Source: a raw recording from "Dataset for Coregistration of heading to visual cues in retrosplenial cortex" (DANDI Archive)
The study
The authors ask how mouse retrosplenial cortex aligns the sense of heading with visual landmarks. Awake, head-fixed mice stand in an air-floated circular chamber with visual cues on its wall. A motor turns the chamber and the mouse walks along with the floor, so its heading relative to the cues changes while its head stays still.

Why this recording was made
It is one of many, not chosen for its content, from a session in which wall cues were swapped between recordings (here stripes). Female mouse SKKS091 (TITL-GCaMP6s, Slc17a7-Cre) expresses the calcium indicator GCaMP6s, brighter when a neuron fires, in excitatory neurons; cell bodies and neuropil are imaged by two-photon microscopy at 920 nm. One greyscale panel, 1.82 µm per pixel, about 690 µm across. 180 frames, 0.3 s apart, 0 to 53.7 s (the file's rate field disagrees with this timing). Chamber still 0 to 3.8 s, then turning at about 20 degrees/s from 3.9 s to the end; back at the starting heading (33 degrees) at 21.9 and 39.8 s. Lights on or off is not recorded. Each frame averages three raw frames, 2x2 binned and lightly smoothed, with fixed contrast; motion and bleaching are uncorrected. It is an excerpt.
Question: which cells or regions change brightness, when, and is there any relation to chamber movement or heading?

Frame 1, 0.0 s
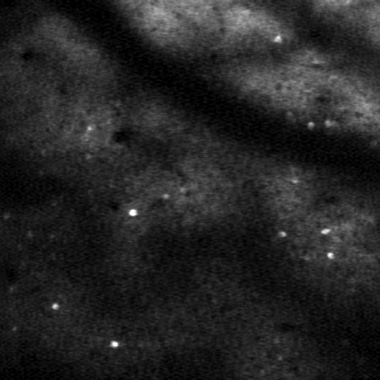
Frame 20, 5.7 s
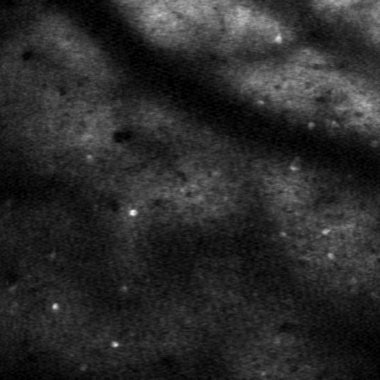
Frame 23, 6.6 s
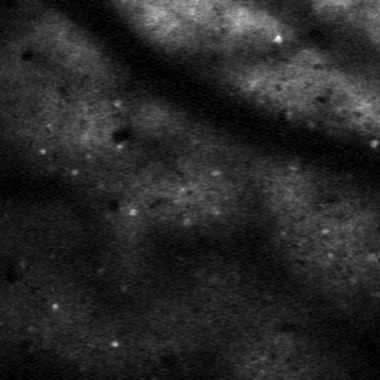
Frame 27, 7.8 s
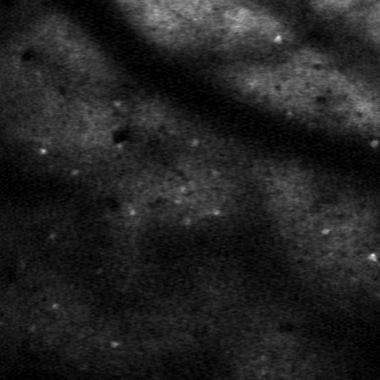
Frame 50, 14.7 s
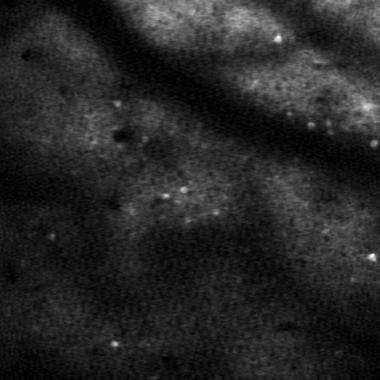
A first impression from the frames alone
One neuron dims and recovers once per turn, with recovery at roughly similar headings on all three turns. Seen: this soma is bright at 0 to 6 s, faint near 8 to 10.5 s, clearer from 12 s and bright by 14.7 to 15.3 s. It stays bright to about 27.6 s, is faint at about 29 to 33 s, is bright again by 35.1 s, dims at 47.4 to 50.1 s, and is bright at 50.4 s. At 20 degrees/s the recoveries fall near 160 to 220, 240 and 210 degrees into turns one, two and three. The last comes between neighbouring frames, as a spike burst would. The other candidate heading cells broke their pattern in turn three, but this one did not, and the notes never followed it across all three turns. Inference: it may have a broad heading or stripe preference that ends in the middle of each turn. The dim phase starts earlier on turn one, and three cycles of an unrelated rhythm of about 18 to 20 s would look similar.

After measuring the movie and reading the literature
One neuron dims three times during three turns
One mouse retrosplenial neuron has a long quiet spell in each of three chamber turns, but the spells shift in heading and length, and fewer than three turns cannot separate a heading preference from slow activity with a similar rhythm.

First, what is missing: the tests that would decide heading tuning (more turns, other cue sets, darkness, walking) cannot be run on this excerpt, and those that could be run on this cell were not significant.

Seen: one small bright excitatory neuron has a long dim spell in each of three turns, the last incomplete. This holds at 12 of 12 analysis settings, but exactly three dips appear in only 4 of 12, because shorter dips intrude. The change is large and local.

Image artefact is unlikely to be the main cause. Texture tracked the cell at first (r = 0.79), the sign the first reader said would refute the finding; without the cell's own rows and surround it fell to 0.17, although 0.41 remained at lower right. A neighbour 16 pixels away moved oppositely. Averaging three raw frames cannot create swings lasting seconds, though it limits jump timing to 0.3 s. Fixed contrast clips bright pixels in 70 frames, which flattens plateaus but not dips. Excerpting matters most: 540 of 7550 raw frames leave under three turns, enough for coincidence to look like tuning.

The dims begin at about 55, 155 and 202 degrees and last about 8-10, 6 and 2 s; the first decline began before rotation. Steep recoveries fall at 243, 282 and 238 degrees, but were chosen after looking, and turn 1 had partly recovered at 194 degrees. Turns 2 and 3 agree (0.65), turns 1 and 3 do not (-0.03); overall p is 0.16 to 0.27. Of 3000 randomised versions of the trace, 41% also dip once per turn, 14% with equal alignment.

Evidence the other way: more ROIs than chance are consistent across turns (14 of 110 and 15 of 134). Aligned once-per-cycle dips exceed every surrogate set at 17.9 s in 4 of 6 movies, main included; at a wrong 20 s period they also do in 4 of 6. Some population heading signal is plausible, so I raise tuning to 0.35 and lower slow activity to 0.55. Cause is untested.

The nearest paper opened is the source, PMC10082791, which reports 14.2% heading-selective neurons and describes a single neuron's heading responses in its Fig. 1G caption. Nothing new is established beyond this cell's shifting dips. The same cell could not be found in the animal's other movie.

Verdict: recurrent dimming seen, "once per turn at similar headings" only partly, heading relation undecided, interest low.

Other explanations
1. Broad, imprecise heading or cue tuning with a trough near 220 degrees, about 0.35. For: turns 2-3 agreement, steep recoveries at 243, 282, 238 degrees, the excess of turn-consistent ROIs, and known heading cells in this preparation. Against: turns 1-3 r = -0.03; decline began before rotation; no test of this cell reaches significance. The still-to-moving change could have disturbed turn 1.

2. A heading signal drifting against the cues across the network, about 0.08. For: the cell's best lags are +54 degrees (turns 1-2) and +78 (1-3, r = 0.85). Against: -18 from 2 to 3, and weak population lag peaks of +18 and -6 degrees (r = 0.19, 0.08). Light state is unrecorded.

3. Focus, motion or neuropil artefact, about 0.02. For: local texture correlated 0.79 with the cell and global texture 0.57, neuropil 0.46, and with wider masks texture still 0.41 at lower right and 0.17-0.26 elsewhere. Against: local texture falls to 0.17 without the cell's rows and a 25-px surround; dim-bright image similarity lies between dim-dim and bright-bright; a neighbour 16 px away anticorrelates (r = -0.29); shifts do not track the cell. A small focal contribution is not excluded.

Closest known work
Nearest: PMC10082791 (opened), the source paper: heading-tuned retrosplenial cells in the same rotating chamber. Same preparation; differs in using whole recordings and deconvolved spikes. What is left as new: nothing established, only that this one cell's quiet spells shift and shorten over three turns.
PMC10781645 (opened): slow population sequences, tens of seconds to minutes, in medial entorhinal cortex of mice on a wheel in darkness. Shows slow rhythms without heading input; different region, generally longer periods, not seen in visual cortex.
PMC10932540 (opened, searched for tuning terms only): retrosplenial and thalamic head direction by tetrodes; nothing on a calcium trough in the passages seen.
PMC10060160 (not opened; abstract opening): head direction drift without referents; bears on rival 2 only.

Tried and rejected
- Focus change as main cause: local texture r = 0.79, 0.17 after excluding the cell's rows and surround.
- Lateral motion: r = 0.05 and -0.02.
- Matching the cell in rec_16005565: different field.
- Coherent network drift: weak here. rec_16005565 shows lags of +48 and +42 degrees (r = 0.29, 0.22), but it has up to 6 px motion and I built no null.
- My earlier statement that once-per-turn dips show no preference for the true period holds for raw counts but not for aligned ones.
- Tests that could not be run: later turns, other cue sets and darkness for this cell; walking or arousal; the authors' own selectivity test.
- The consistency test can find a case: ROI (218,264) gives 0.81, 0.85, 0.58, p = 0.004 uncorrected.

